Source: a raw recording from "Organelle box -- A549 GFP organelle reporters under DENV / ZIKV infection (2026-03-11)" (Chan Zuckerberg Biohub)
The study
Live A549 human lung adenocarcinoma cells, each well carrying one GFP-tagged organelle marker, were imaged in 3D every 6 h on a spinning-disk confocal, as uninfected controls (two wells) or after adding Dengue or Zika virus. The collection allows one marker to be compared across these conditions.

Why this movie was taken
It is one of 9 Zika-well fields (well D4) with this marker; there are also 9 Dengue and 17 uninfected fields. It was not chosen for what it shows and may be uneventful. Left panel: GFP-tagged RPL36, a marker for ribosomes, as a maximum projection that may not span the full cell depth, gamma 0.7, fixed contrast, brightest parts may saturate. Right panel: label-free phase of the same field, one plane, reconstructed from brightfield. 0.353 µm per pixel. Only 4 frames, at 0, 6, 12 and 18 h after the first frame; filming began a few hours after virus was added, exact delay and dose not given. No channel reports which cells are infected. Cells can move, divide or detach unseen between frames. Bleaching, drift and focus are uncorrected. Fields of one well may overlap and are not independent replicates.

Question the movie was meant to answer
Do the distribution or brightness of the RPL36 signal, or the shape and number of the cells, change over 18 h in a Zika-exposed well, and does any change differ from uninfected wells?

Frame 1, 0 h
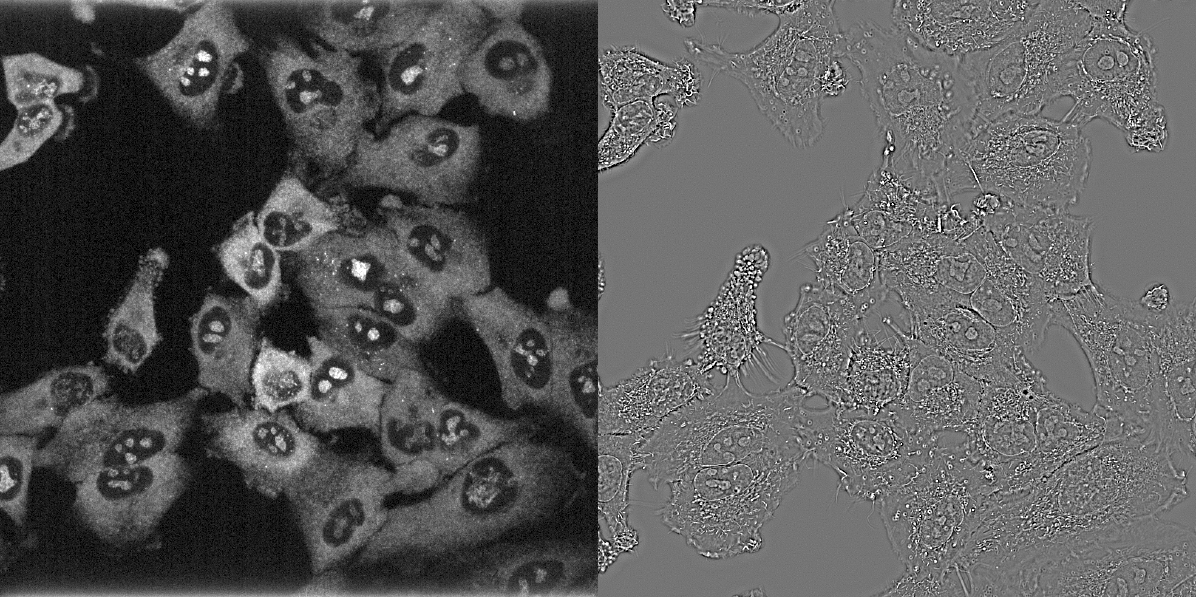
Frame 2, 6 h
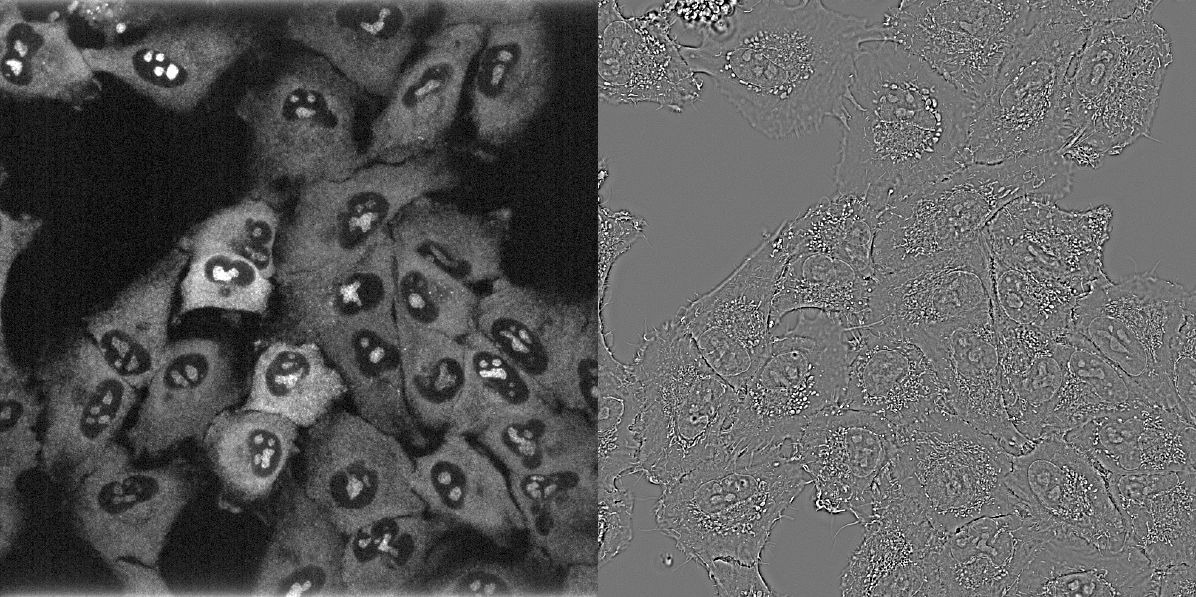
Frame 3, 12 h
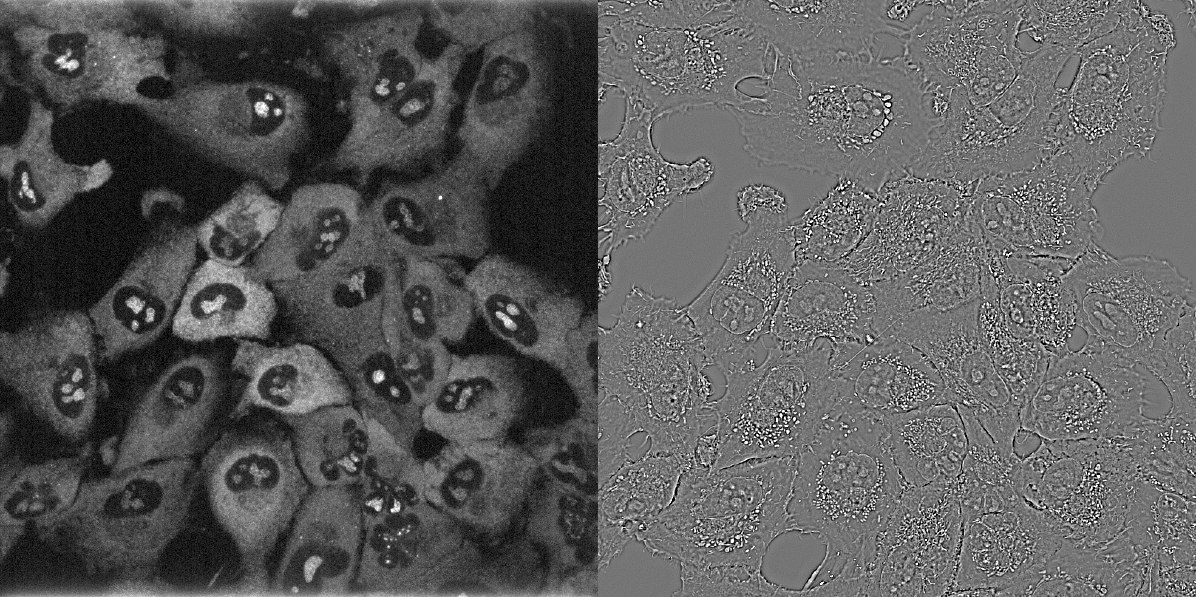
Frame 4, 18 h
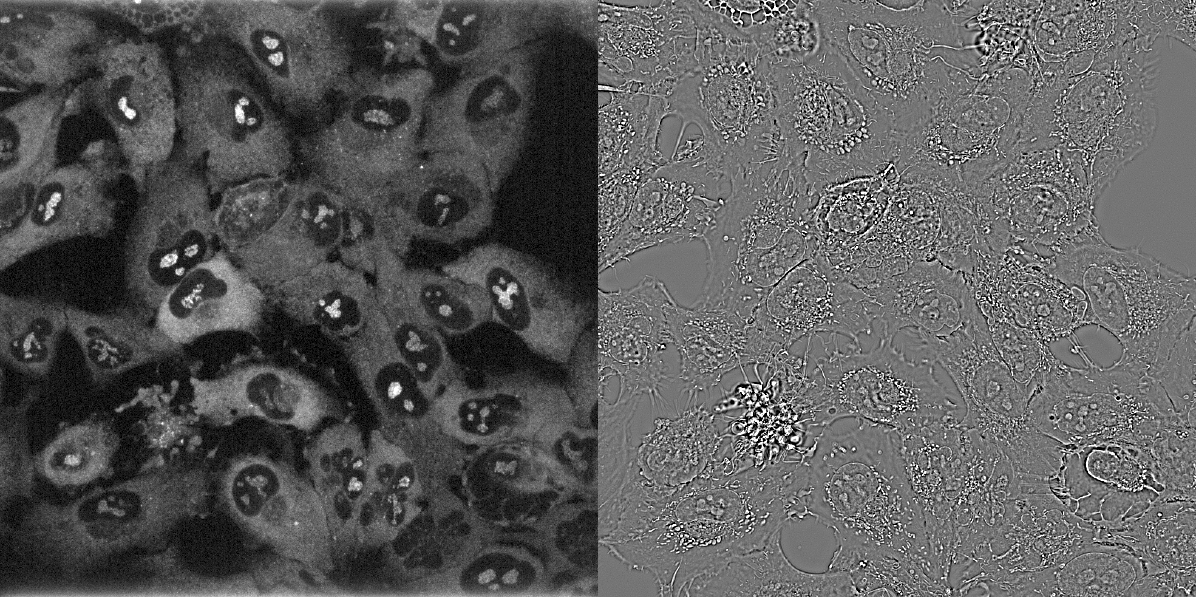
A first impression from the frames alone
Rounded ribosome-poor domains press into nuclei and become more frequent and sharper. Frames: smooth patches of reduced, but not absent, RPL36 signal fill concave hollows in the nucleus. They become clearer between 12 and 18 h. Signal that is reduced rather than absent fits a dense membrane or vesicle compartment that partly excludes ribosomes, rather than an empty vacuole. Known: flavivirus replication membranes can collect beside the nucleus, where the centrosome and Golgi also sit. Inference: this could be a label-free negative image of a replication compartment, or an enlarged Golgi-centrosome region. Weaker hollows in uninfected wells keep this uncertain.

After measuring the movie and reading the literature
Ribosome-poor pockets dent nuclei in Zika-exposed cells
In one Zika-exposed well, 14 of about 71 cells counted at 18 hours had a rounded, ribosome-poor patch against the nucleus, against none of about 85 in the uninfected and dengue fields checked; it looks like the known Zika 'viroplasm', but nothing in the film shows which cells were infected.

First, what is missing. No channel shows virus, ER, Golgi or infection, so the identity of the patches is untested; there is one Zika well; and no automatic measurement reproduced the contrast described below. One ring-depletion score found no Zika-uninfected difference (p=0.75) and ranked Dengue highest, although it kept only 5 of 17 clear examples.

What is seen: several A549 cells in the Zika-exposed field carry a rounded patch beside the nucleus where GFP-RPL36 is dimmer than the cytoplasm but brighter than nucleoplasm, with the nucleus curved around it. In 12 hand-placed, selected ROIs (11 cells) the patch held 55-87% of neighbouring cytoplasmic signal, nucleoplasm 17-36%. At 13 of 16 sites the edge lay at 3.7-5.8 um radius; 2 sites showed no deficit. Phase over the patches is textured, so 'smooth' fits only the GFP.

Does it follow Zika? I shuffled nucleus-centred crops from six movies and sorted them before revealing origin, though I had already seen the movies. At 18 h clear patches were in 14 of about 71 nuclei in three Zika fields, 0 of 46 uninfected and 0 of 39 Dengue. The Zika fields gave 1/53, 2/69 and 6/65 at 0, 6 and 12 h; uninfected had one at 12 h. The 12 h contrast is not significant (p=0.06). Of the 14 cells, 11 showed a deficit when measured. Ambiguous patches were as many in uninfected as in Zika fields at 18 h (4 each). So clear patches becoming more frequent is supported in this well; sharpening in a single cell is not (0.86 then 0.82).

Best explanation (inferred, about 70%): the Zika viroplasm. PMC8699624 reports ER compacting into one compartment beside a concave nucleus, in 23% of infected cells at 12 h and 79% at 24 h, DENV slower. Perinuclear compartments form live in HeLa (PMC10754076), perinuclear factories were seen for Zika but not DENV-2 (PMC5915449), and virus-altered ER generally lacks ribosomes by EM (PMC8435300). The ordinary Golgi-centrosome zone sits in the same place and probably explains the faint control patches; the Zika compartment itself contains both. A projection that does not span the cell could make a nuclear lobe look grey in single cells, but a full maximum projection would tend to hide a deficit, and the same projection gave no clear case in controls at 18 h.

The biology is known. Left as new, in a limited search, is the live negative image with a ribosomal protein. The dataset has no paper. Staining matched cells for dsRNA or NS3, ER and Golgi would decide; the archive's GOLGA2 wells could test the Golgi rival.

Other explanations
(1) Ordinary Golgi-centrosome region of A549 cells: for, dim juxtanuclear zones exist in controls (ambiguous crops: uninfected 4 at 18 h and 3 at 0 h) and this region normally sits in the nuclear hollow; against, clear patches 14/71 v 0/46. The reported Zika compartment itself contains centrosome and Golgi, so the two overlap. About 0.15. (2) Stress, density or well effect on Golgi/ER without a replication compartment: for, one Zika well; against, the Dengue field had more counted nuclei at 18 h (39) than any Zika field (17-28) and no clear patch. About 0.10. (3) Projection or optical effect (limited z-range, cell overlap, an out-of-focus nuclear lobe): for, the archive projection may not span the cell and a lobe below the range could look grey - the deepest patch (0.55, main 441,182) is the likeliest such case; against, a full maximum projection would tend to hide a deficit, closed rounded outlines repeat, and the same projection in controls gave no clear case. About 0.05. (4) Empty vacuoles: dark vacuoles elsewhere look, by eye, nearer nucleoplasm; measured patches keep 55-87% of cytoplasmic signal. Negligible.

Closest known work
PMC8699624 (opened by passages; closest): ZIKV in SNB19 cells makes a compact toroidal or spherical ER viroplasm beside the nucleus, nucleus typically a concave bean shape, 23% of infected cells at 12 h and 79% at 24 h p.i., DENV-2 similar but slower. Same position, nuclear shape and timing; differs in cell line, fixed ER/antigen staining, no ribosome reporter. PMC10754076 (opened by passages): super-resolution live imaging in HeLa of ER clusters merging into perinuclear main replication compartments; positive ER label. PMC5915449 (opened by passages): Vero 76, perinuclear ZIKV factories from 12 h, DENV-2 lacking visible ones; fits the Zika/Dengue contrast. PMC8435300 (opened by passages): EM in glioblastoma, ribosomes generally missing on ER of type 2 factories and on virion-containing ER. PMC13517270 (opened by passages): ZIKV compartment at nuclear periphery around centrosome with Golgi. PMC7708840 (not opened, abstract opening): dense tubular ER matrix in central ER. Left as new: only the live negative image with a tagged ribosomal protein in A549 cells.

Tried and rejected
No automatic method reproduced the contrast. The first patch counter fired in most nuclei of every condition, 12/12 in one uninfected frame. A second nucleus segmentation outlined gaps and missed nuclei. A segmentation-free detector fired on cell borders: score>2 at 18 h was Zika 12, 7, 8, Dengue 12, uninfected 4, 2. A ring-depletion score measured only 14 Zika, 12 Dengue and 9 uninfected nuclei at 18 h, gave Zika v uninfected p=0.75, mean 0.091, 0.166 and 0.074, and kept only 5 of 17 clear crops. These failed the positive control, so they do not show absence, but the contrast rests on sorting by eye after I had seen the movies. A first ROI script crashed (redone in 31). A hollow-core toroid was not seen. DENV_3, ZIKV_4 and the other uninfected fields were not opened (limit of 5).

